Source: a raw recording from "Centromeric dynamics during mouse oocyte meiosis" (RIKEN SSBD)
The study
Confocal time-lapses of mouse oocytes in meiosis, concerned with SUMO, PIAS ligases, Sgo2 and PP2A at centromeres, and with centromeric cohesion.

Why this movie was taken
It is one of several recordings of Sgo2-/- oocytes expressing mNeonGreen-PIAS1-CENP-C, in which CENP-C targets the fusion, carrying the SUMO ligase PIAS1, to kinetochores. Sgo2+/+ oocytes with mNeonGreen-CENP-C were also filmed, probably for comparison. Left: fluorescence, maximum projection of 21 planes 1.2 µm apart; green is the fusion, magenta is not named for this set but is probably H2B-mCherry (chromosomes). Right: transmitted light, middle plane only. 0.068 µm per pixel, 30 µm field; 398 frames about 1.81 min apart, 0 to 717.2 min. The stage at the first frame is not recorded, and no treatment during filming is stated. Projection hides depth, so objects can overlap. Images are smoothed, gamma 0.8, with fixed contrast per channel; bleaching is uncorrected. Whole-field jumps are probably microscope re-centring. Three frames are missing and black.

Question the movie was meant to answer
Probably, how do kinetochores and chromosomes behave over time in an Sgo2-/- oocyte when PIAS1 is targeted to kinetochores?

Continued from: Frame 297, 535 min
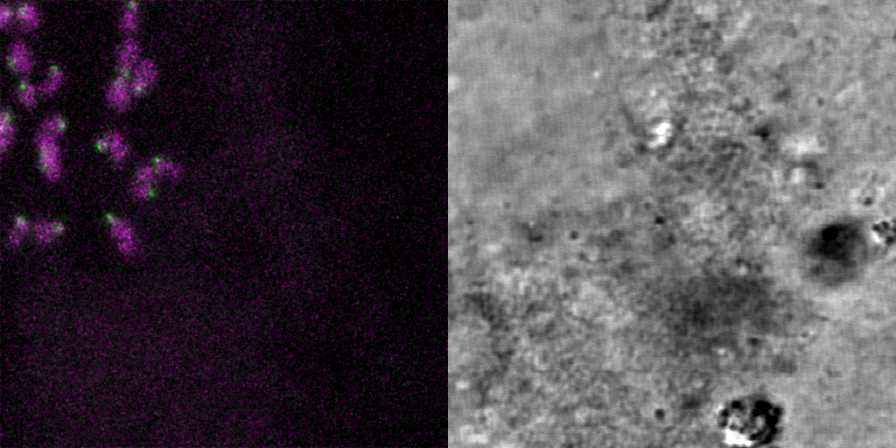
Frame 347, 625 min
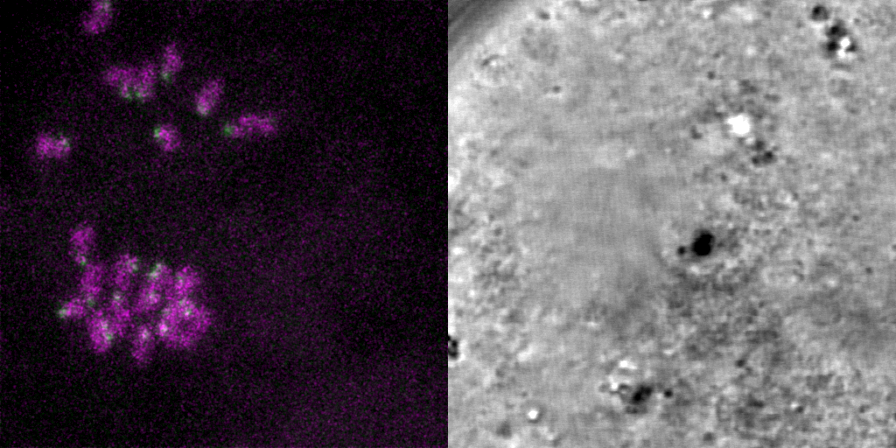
The oocyte still appears to be in M phase, and its spindle is probably collecting part of the chromosomes while others stay scattered. By 555 min about a dozen bodies have drawn together, partly outside the view. From 558 min one group roughly 9–13 µm long, holding about half to two-thirds of the visible chromatin, is present in every image examined. It loosens and elongates around 591 and 609 min and rounds up again, and by 625 min about 15 bodies form a group roughly 10 µm wide. Individual chromosomes cannot be followed through the drift, but this continuity favours one lasting assembly over successive regroupings. Sister pairs or chromatids attached to both poles could be held there, while others attached to one pole stray.

At 625 min about eight other bodies lie up to 15 µm beyond the group. Between the two sets lies a granule-poor zone that probably contains spindle microtubules. Several outlying rods point their single kinetochore tip toward that zone, which suggests directed pull. The group's kinetochores face mixed directions, so it is neither a clear plate nor a convincing pole. The unequal sets were not seen segregating from a plate, so this is not evidence of anaphase II, and no nuclei reform.

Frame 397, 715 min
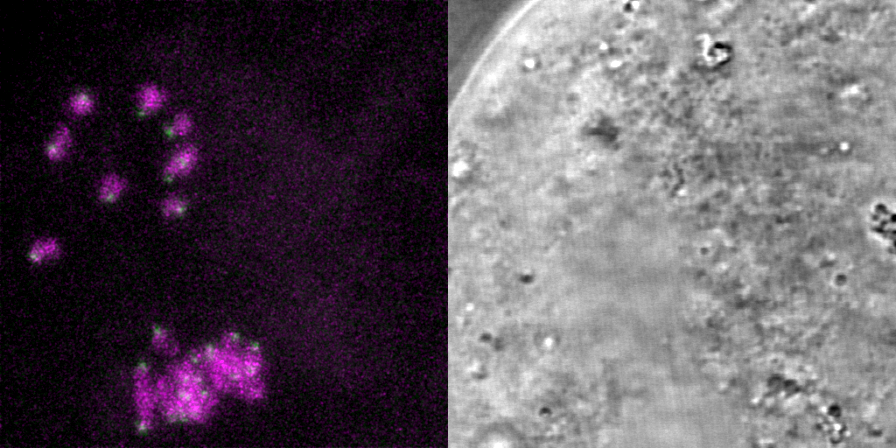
The oocyte ends this period still in M phase, with its chromosomes divided between a plate-like band and bodies held near the poles. The group at 625 min flattens into a band by about 632 min, and this persists to 715 min, roughly 8–11 µm long and 4–6 µm wide. Kinetochores line both its long edges at 656 min, as on a spindle equator. It may contain remaining sister pairs, single chromatids attached to both poles, or chromatids whose arms are pushed there by chromokinesins.

About seven to nine separate bodies form a loose ring beside the band at 656 and 685 min. Most point a single kinetochore tip inward, as single chromatids attached to one pole would. Bodies flank both sides of the band at 670 and 701 min, favouring a bipolar spindle. By 715 min kinetochore directions are more mixed.

The lasting band shows that the spindle can still align some chromosomes after many have scattered. No anaphase or nuclear reformation appears. The effect of PIAS1 cannot be isolated without controls.

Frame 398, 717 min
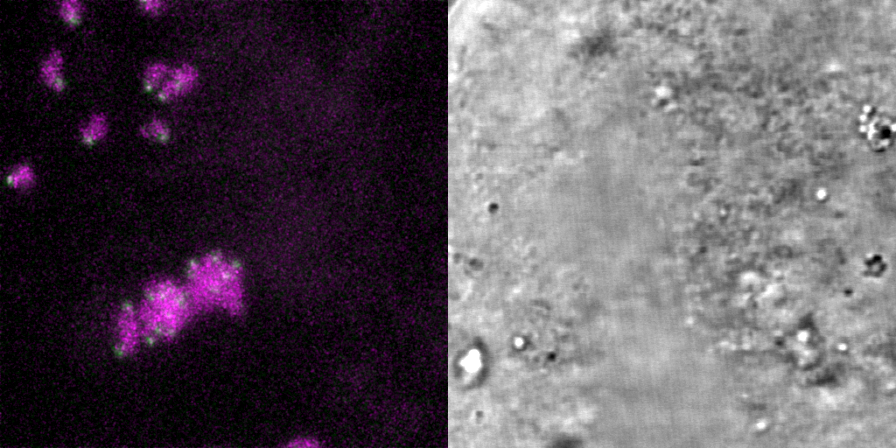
The chromosomes remain in M phase, and the spindle probably now pulls one stray chromatid into its plate. The whole field moves by about 5 µm, which is re-centring. Allowing for that, the body just outside the band at 715 min, its kinetochore facing away, is no longer separate, so it has probably joined the band, though it could have moved in depth. The neighbouring rod still has a focus at each end, but these are now about 3 µm apart rather than 4 µm. That suggests changing tension or tilt on an attached sister pair, or two overlapping chromatids.

The band sits in the granule-poor zone, with kinetochores along both long edges, and a chromosome comes into view on its far side, supporting a bipolar spindle. Most single bodies on the near side point their kinetochore toward the band, less mixed than noted at 715 min, as expected if a pole lies between them. No anaphase begins by the end.

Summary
Meiosis must first part homologs and then sisters, so arm cohesin is cleaved first while Sgo2–PP2A normally shields centromeric cohesin. In this Sgo2-/- oocyte, bivalents stayed intact from 0 to 199 min. Opposing microtubules appeared to pull their kinetochores, and several bivalents left the plate whole and returned (31–56 min). The spindle then probably tilted toward the viewer, revealing about 18–20 bodies, most with two main foci (193 min). At 199–201 min nearly all broke up together, most likely because separase cut arm cohesin at anaphase I. One homolog set then moved aside and out of the imaged depth (211–215 min). The fusion spread along the chromatin of the retained set, doubling relative to histone by 213 min, and fell again at 273–293 min. That set crowded together, then scattered by 309 min into more bodies than 20 dyads could give (327 min), many with one terminal focus or tight pair (444 min). Part of it gathered from about 555 min and flattened into a lasting plate-like band, with other bodies outside (632–717 min). Chromatin stayed condensed, with no second segregation or nuclear reformation seen.

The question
The movie answers it partly. With PIAS1 targeted to kinetochores and Sgo2 absent, bivalents hold together until an abrupt anaphase I, and two sets part (201–215 min). Sisters apparently stay close at first, then many separate and scatter (294–309 and 444 min). A second oocyte of this genotype with the same fusion follows the same sequence. PIAS1 targeting therefore did not visibly preserve sister pairing. Individual chromatids at metaphase II are already known when Sgo2 cannot protect cohesin [PMC3816256], so loss of Sgo2 alone could explain the scatter. Isolating PIAS1's effect needs Sgo2-/- oocytes with CENP-C alone and Sgo2+/+ oocytes with PIAS1 targeted. The available Sgo2+/+ CENP-C recording ends in anaphase I, before sister pairing can be judged. A bright chromatin mass near the cell boundary (316–323 min) is probably the first polar body's, but only its edge is seen. Chromosomes also left the view, so exact counts remain uncertain.

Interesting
1. Whole bivalents leave the plate and return (31–56 min). Their attachments may be turning over, or force may be poorly balanced without Sgo2-recruited MCAK; loss of Sgo2 is known to delay bi-orientation and increase bivalent stretching [PMC3816256]. The movements are clear, the cause uncertain. Track kinetochores in 3D across genotypes, with tubulin labelled and MCAK restored.

2. The PIAS1 fusion covers chromosome arms from about 211 to 275 min and leaves them just as the chromosomes loosen and scatter. It probably follows falling and then rising Cdk1 activity, with crowding or residual linkage holding sisters meanwhile. The redistribution is well supported and repeats in a second oocyte; its effect on cohesion is unknown. Image SUMO2/3 and Rec8 through this window with catalytically dead PIAS1, and depolymerise microtubules before scatter to see whether sisters still part.

3. A plate-like band forms after apparent sister loss and lasts over 80 min, with many outlying kinetochores facing it (632–717 min). Remaining sister pairs, merotelic chromatids or chromokinesin-driven arms could build it. The band is clear, its composition unknown. Chromosome spreads, cold-stable microtubule imaging and chromokinesin depletion could distinguish these.

